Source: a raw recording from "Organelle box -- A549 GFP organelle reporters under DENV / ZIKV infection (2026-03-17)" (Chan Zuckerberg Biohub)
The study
Live A549 human lung adenocarcinoma cells, each well carrying one GFP-tagged organelle marker, were imaged in 3D every 6 h on a spinning-disk confocal in two uninfected wells, one Dengue-infected well and one Zika-infected well. The archive says only that filming began a few hours after virus was added to the infected wells, and gives no dose.

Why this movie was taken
It is one field from uninfected control well A5, part of a collection made to compare organelle reporters with and without infection; it was not chosen for what it shows. Left panel: GFP-tagged G3BP1, a marker for stress granules, as a maximum projection that may not span the cells' whole depth (gamma 0.7; brightest parts can saturate). Right panel: label-free phase of the same field, one plane. Five frames at 0, 6, 12, 18 and 24 h after the first frame; 0.353 µm per pixel in the caption. Cells can move, divide or detach unseen between frames. Bleaching, drift and focus are uncorrected. Contrast is fixed across movies of this marker. Fields of one well may overlap and are not independent replicates.

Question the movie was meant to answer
Without virus, how is G3BP1-GFP distributed in these cells, and do its distribution, its brightness, or the number and shape of the cells change over 24 h?

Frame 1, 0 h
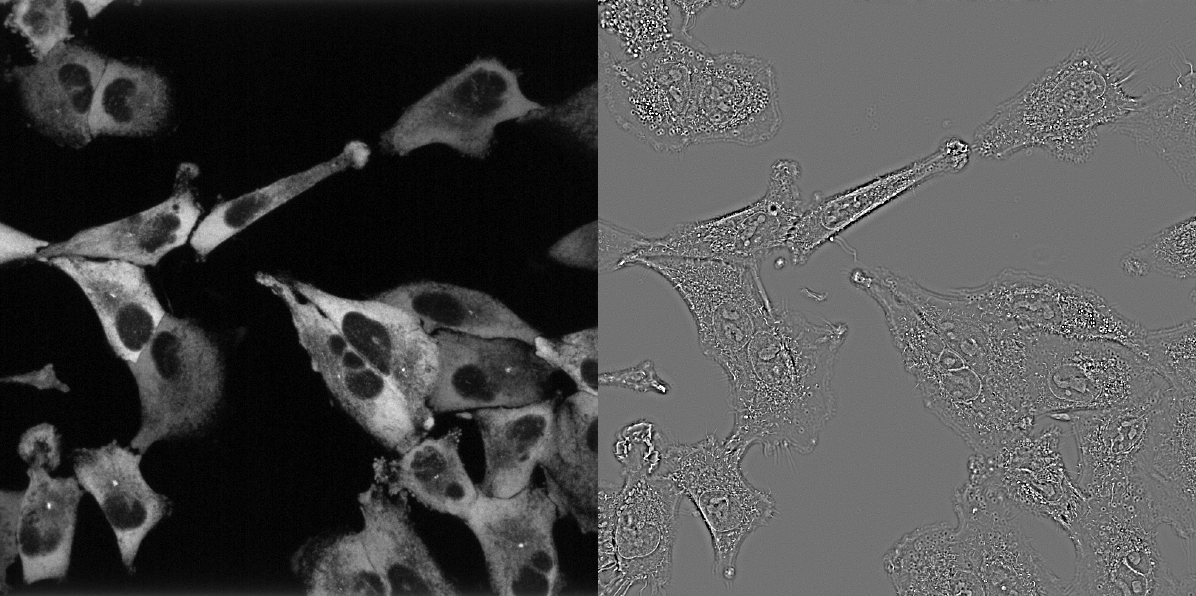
These A549 cells are unstressed by the reporter's main criterion: G3BP1-GFP is spread through the cytoplasm and largely excluded from nuclei, which appear as dark ovals. G3BP1 is an RNA-binding protein that normally stays dispersed while ribosomes occupy mRNA. In other work, when stress stalls initiation, for example through eIF2α phosphorylation, polysomes run off and the exposed mRNA helps G3BP1 condense into stress granules [PMC10824102]. Dengue and Zika can interfere with that response [PMC6613768], so this uninfected well shows what G3BP1 does over 24 h of culture and imaging alone.

About ten of the roughly 26 cells and part-cells in view carry a bright punctum, usually just one and often near the nucleus, against a still-bright cytoplasm. They could be small G3BP1 assemblies or reporter aggregates; a full stress response would usually give many granules and deplete the diffuse pool. Signal differs between neighbours, probably reflecting both expression level and thickness, since thin, spread edges are dimmer.

The cells are subconfluent, covering about 40% of the field, with open substrate to spread into. Phase shows granular cytoplasm, nucleoli, and fine protrusions or retraction fibres at some margins; several cells are elongated with knobbly ends, suggesting migration or retraction. In the central cluster two bright cells lie pressed together along a narrow border, one with a single large nucleus and the other with three separate nuclear profiles, consistent with a multinucleated or lobed nucleus, perhaps from an earlier faulty division.

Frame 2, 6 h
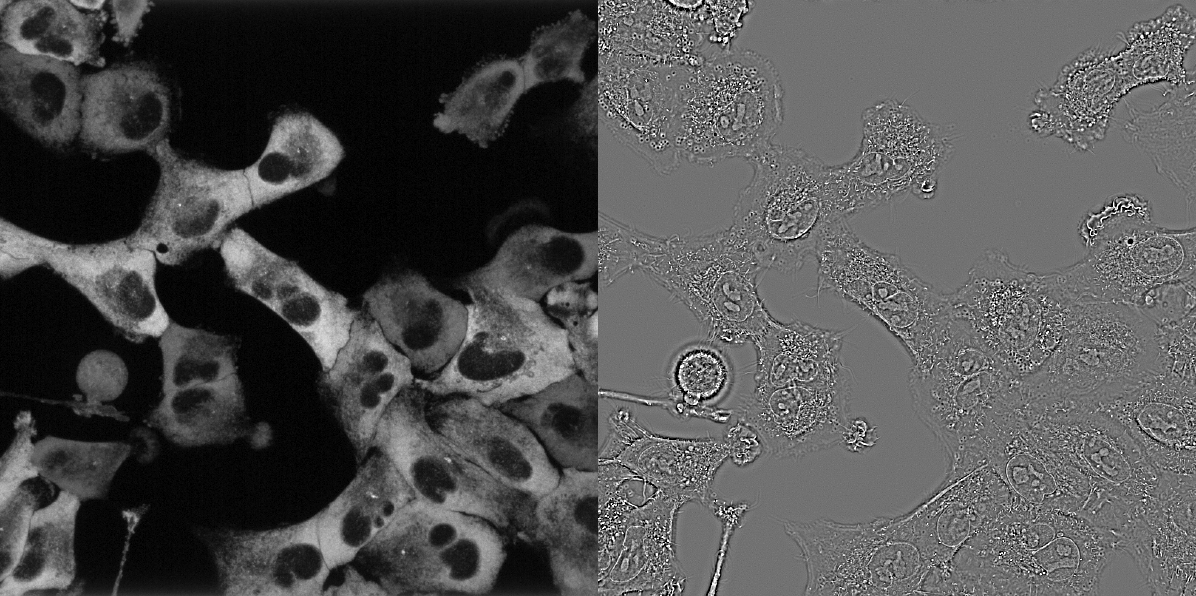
The cells keep G3BP1 dispersed over these 6 h while they migrate and probably divide. The reporter still fills the cytoplasm and spares nuclei, with isolated puncta in a minority of cells, so moving and reshaping have not been accompanied by a visible stress-granule response.

The dim cell left of centre has been replaced by two equally dim cells with facing nuclei and a thin, straight border, as expected if it divided and its daughters shared its reporter. The isolated cell near the upper gap has likewise given way to two smaller, similarly dim cells joined along a border, possibly a second sister pair, although a neighbour could have crawled in. A nearby cell left of the dim pair is now a smooth sphere, about 18 µm across, with G3BP1 throughout and no dark nucleus. It is probably mitotic, since nuclear-envelope breakdown lets cytoplasmic protein mix into the nuclear space, and phase shows fine fibres radiating from it like those left by a rounding cell; but phase shows no clear chromosome plate, so a detaching or dying cell remains possible.

Cells now bridge the central gap, and more occupy the field, which is about half covered, through migration, division or both. At least two neighbouring cells in the central cluster show several nuclear profiles.

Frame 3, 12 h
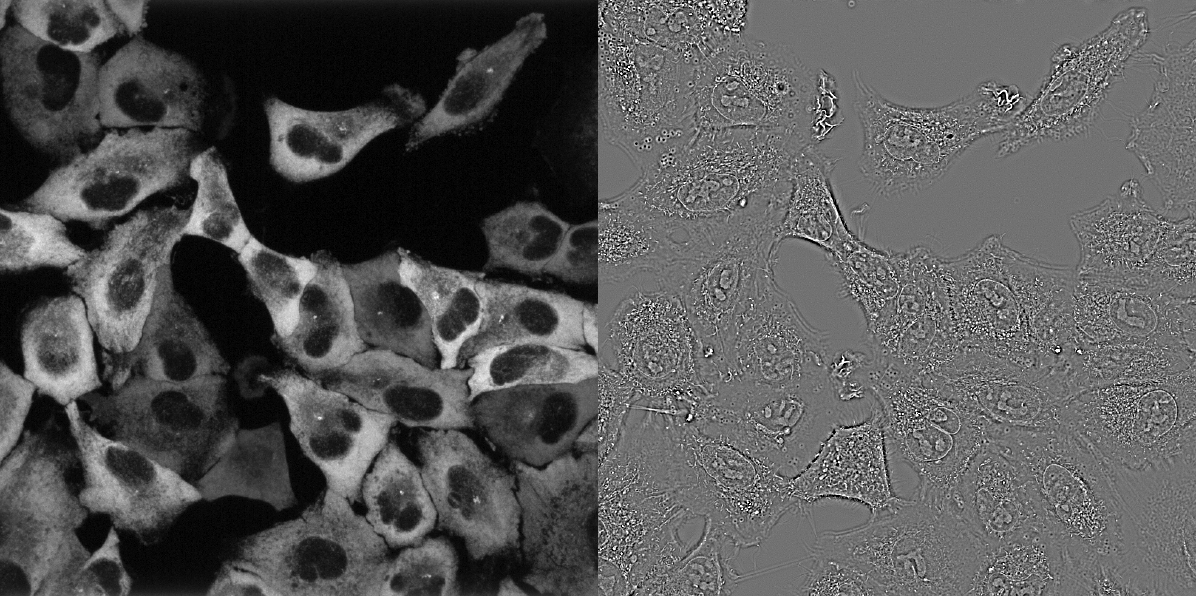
The cells are closing the gaps in the sheet while G3BP1 remains dispersed, so crowding and 12 h of imaging have not triggered a visible stress-granule response. Most cells still have only one or a few puncta, some beside the nucleus or between nuclear profiles. With the cytoplasmic pool undepleted, these look more like small assemblies or aggregates than a spreading stress response.

The probable daughter pair is still recognisable as two dim neighbours sharing a border, now larger and with nuclei farther apart, which fits respreading after division. More cells crowd the left and centre, by migration, division or both, while the bright cell above has lost its link to the central chain and now touches an elongated neighbour, so contacts form and break.

The sphere is gone, and division, respreading or detachment could each explain that. Below the pair, a dim, sharp-edged cell shows no clear nuclear shadow; it is probably contracted and thick, with overlying cytoplasm masking the nucleus in projection.

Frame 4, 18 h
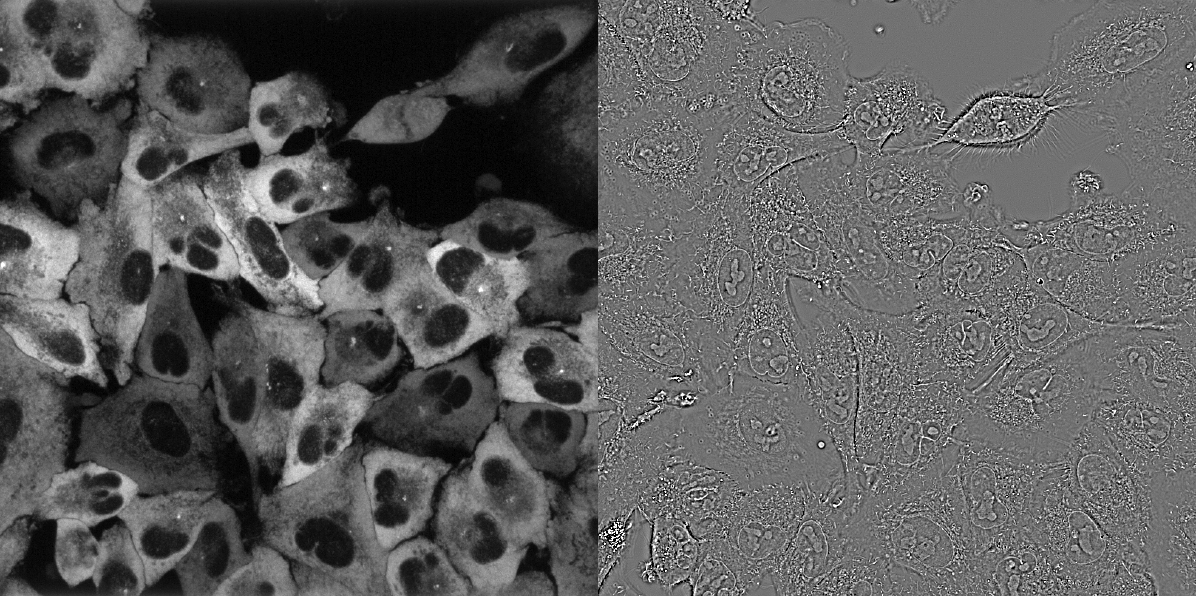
The cells have turned the broken chain into a nearly continuous sheet, yet G3BP1 stays dispersed, so closer contact has still not brought on a visible stress-granule response. The large central gap is mostly filled by spread cells, while open substrate remains mainly at the top. More cells occupy the field, through migration, division or both. Puncta remain sparse; one central cell has a short row beside its nucleus, but its diffuse pool looks undepleted.

The dim pair still shares a border and low reporter level, supporting the sister-cell reading, although the upper cell is now tapered and the lower one broad.

Several cells have notched nuclei or two or three separate profiles, one of them small, probably reflecting nuclear lobing or imperfect chromosome segregation.

Near the upper gap, a contracted spindle-shaped cell has many retraction fibres and no nuclear oval, only a thin dark band across G3BP1. That band could be a chromosome plate, making mitosis plausible; a fold or contraction before detachment could look similar.

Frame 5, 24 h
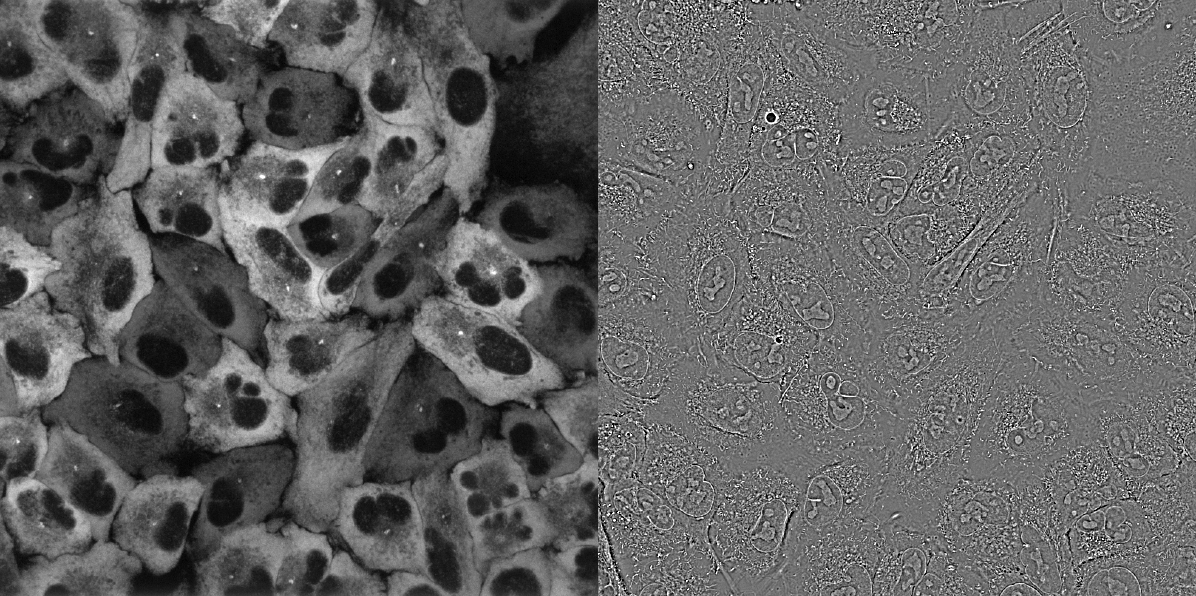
The cells have closed most of the sheet, and G3BP1 still fills the cytoplasm and spares the nuclei, so 24 h of culture, crowding and imaging produced no visible stress-granule response. Spread cells fill the upper gap, and no general loss of reporter brightness is obvious. Cells are more numerous and many are more tightly packed, one squeezed into a narrow strip between neighbours, probably through division plus migration.

Many cells hold one punctum, often within a dimmer, grainy zone beside the nucleus. That position suggests reporter collected near the centrosome, but no centrosome marker tests this.

The spindle-shaped cell is gone, and spread cells with clear nuclei occupy its place, compatible with completed mitosis but not proof of it. Three dim cells now lie where the dim pair was, so one may have divided again or another moved in. Toward the lower right, two small adjoining cells each show several rounded nuclear profiles, possibly sisters from a recent, imperfect division.

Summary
G3BP1 is an RNA-binding protein that, in other work, condenses with untranslated mRNA into stress granules when translation initiation stalls. In these uninfected A549 cells it stayed dispersed through the cytoplasm and largely out of nuclei from 0 to 24 h, so nothing in culture, crowding or imaging triggered a visible granule response at the sampled times. The reporter is able to show one: in a Zika-infected and a Dengue-infected field of the same experiment, some cells fill with many G3BP1 granules, from about 12 h in the first and 18 h in the second, whereas two further uninfected fields stay diffuse.

Meanwhile the population changed greatly. At 0 h the cells were subconfluent, covering about 40% of the field, several elongated. By 6 h they bridged the central gap, a probable sister pair lay where one dim cell had been, with a possible second pair near the upper gap, and one sphere had G3BP1 throughout, probably in mitosis. At 12 h the dim pair had respread and the sphere was gone. At 18 h cells filled most of the centre, and a spindle-shaped cell had a dark band across its G3BP1, possibly a chromosome plate. By 24 h the sheet covered about 95% of the field. Division probably drove much of the filling, helped by migration and spreading, but 6 h gaps hide the events themselves.

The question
The movie answers this partly. Distribution is clear: all five frames show diffuse cytoplasmic G3BP1, with sparse puncta and no obvious depletion of the diffuse pool. More cells with a punctum are in view at 24 h, but bright puncta per area of cell do not rise: about 2 per 1000 µm² at 0 h and 1.1 to 1.4 afterwards, so the gain mainly follows the extra cells. Detection still depends on focus and projection. Brightness varies strongly between cells, while the typical in-cell level, after undoing the gamma, stays within about 10% of its starting value; another uninfected well dims by about a fifth, so cell thickness, focus, changing cell mix and possible bleaching prevent a firm claim about expression. Cell number more than doubles, from about 26 to 57 cells and part-cells, and shapes shift from spread or elongated to packed and polygonal. Because the count includes cells cut by the field edge, division cannot be separated from cells moving in. Granules that formed and dissolved between frames would be missed, and one field cannot represent the well.

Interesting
1. Many cells have lobed nuclei or several nuclear profiles, some small; one cell in the central cluster already has three at 0 h, and two adjoining cells at 24 h each have several. This could reflect chromosome missegregation or nuclear lobing. The profiles are clear, their cause uncertain. A DNA and lamin stain in 3D would separate lobes from micronuclei, and histone imaging every few minutes would show their origin. Comparing untagged A549 cells would test a reporter effect.

2. Many cells have one G3BP1 punctum, and at 24 h it often lies within a dimmer, grainy juxtanuclear zone. It could be reporter collected near the centrosome, an aggregate or a small assembly. Such puncta are present from 0 h and do not become denser as the sheet fills, which argues against a building stress response. Confidence in their identity is low. Staining pericentrin, endogenous G3BP1 and poly(A) RNA, plus cycloheximide, which inhibits classical stress granules [PMC10824102], would help distinguish these.

3. Neighbours differ strongly in reporter level, yet the brightest cells do not fill with granules. Expression at these levels may therefore be insufficient for condensation; I am moderately confident. The infected wells show that this reporter line can form granules, but not whether the threshold depends on expression. Arsenite treatment of cells sorted by GFP level would test that.

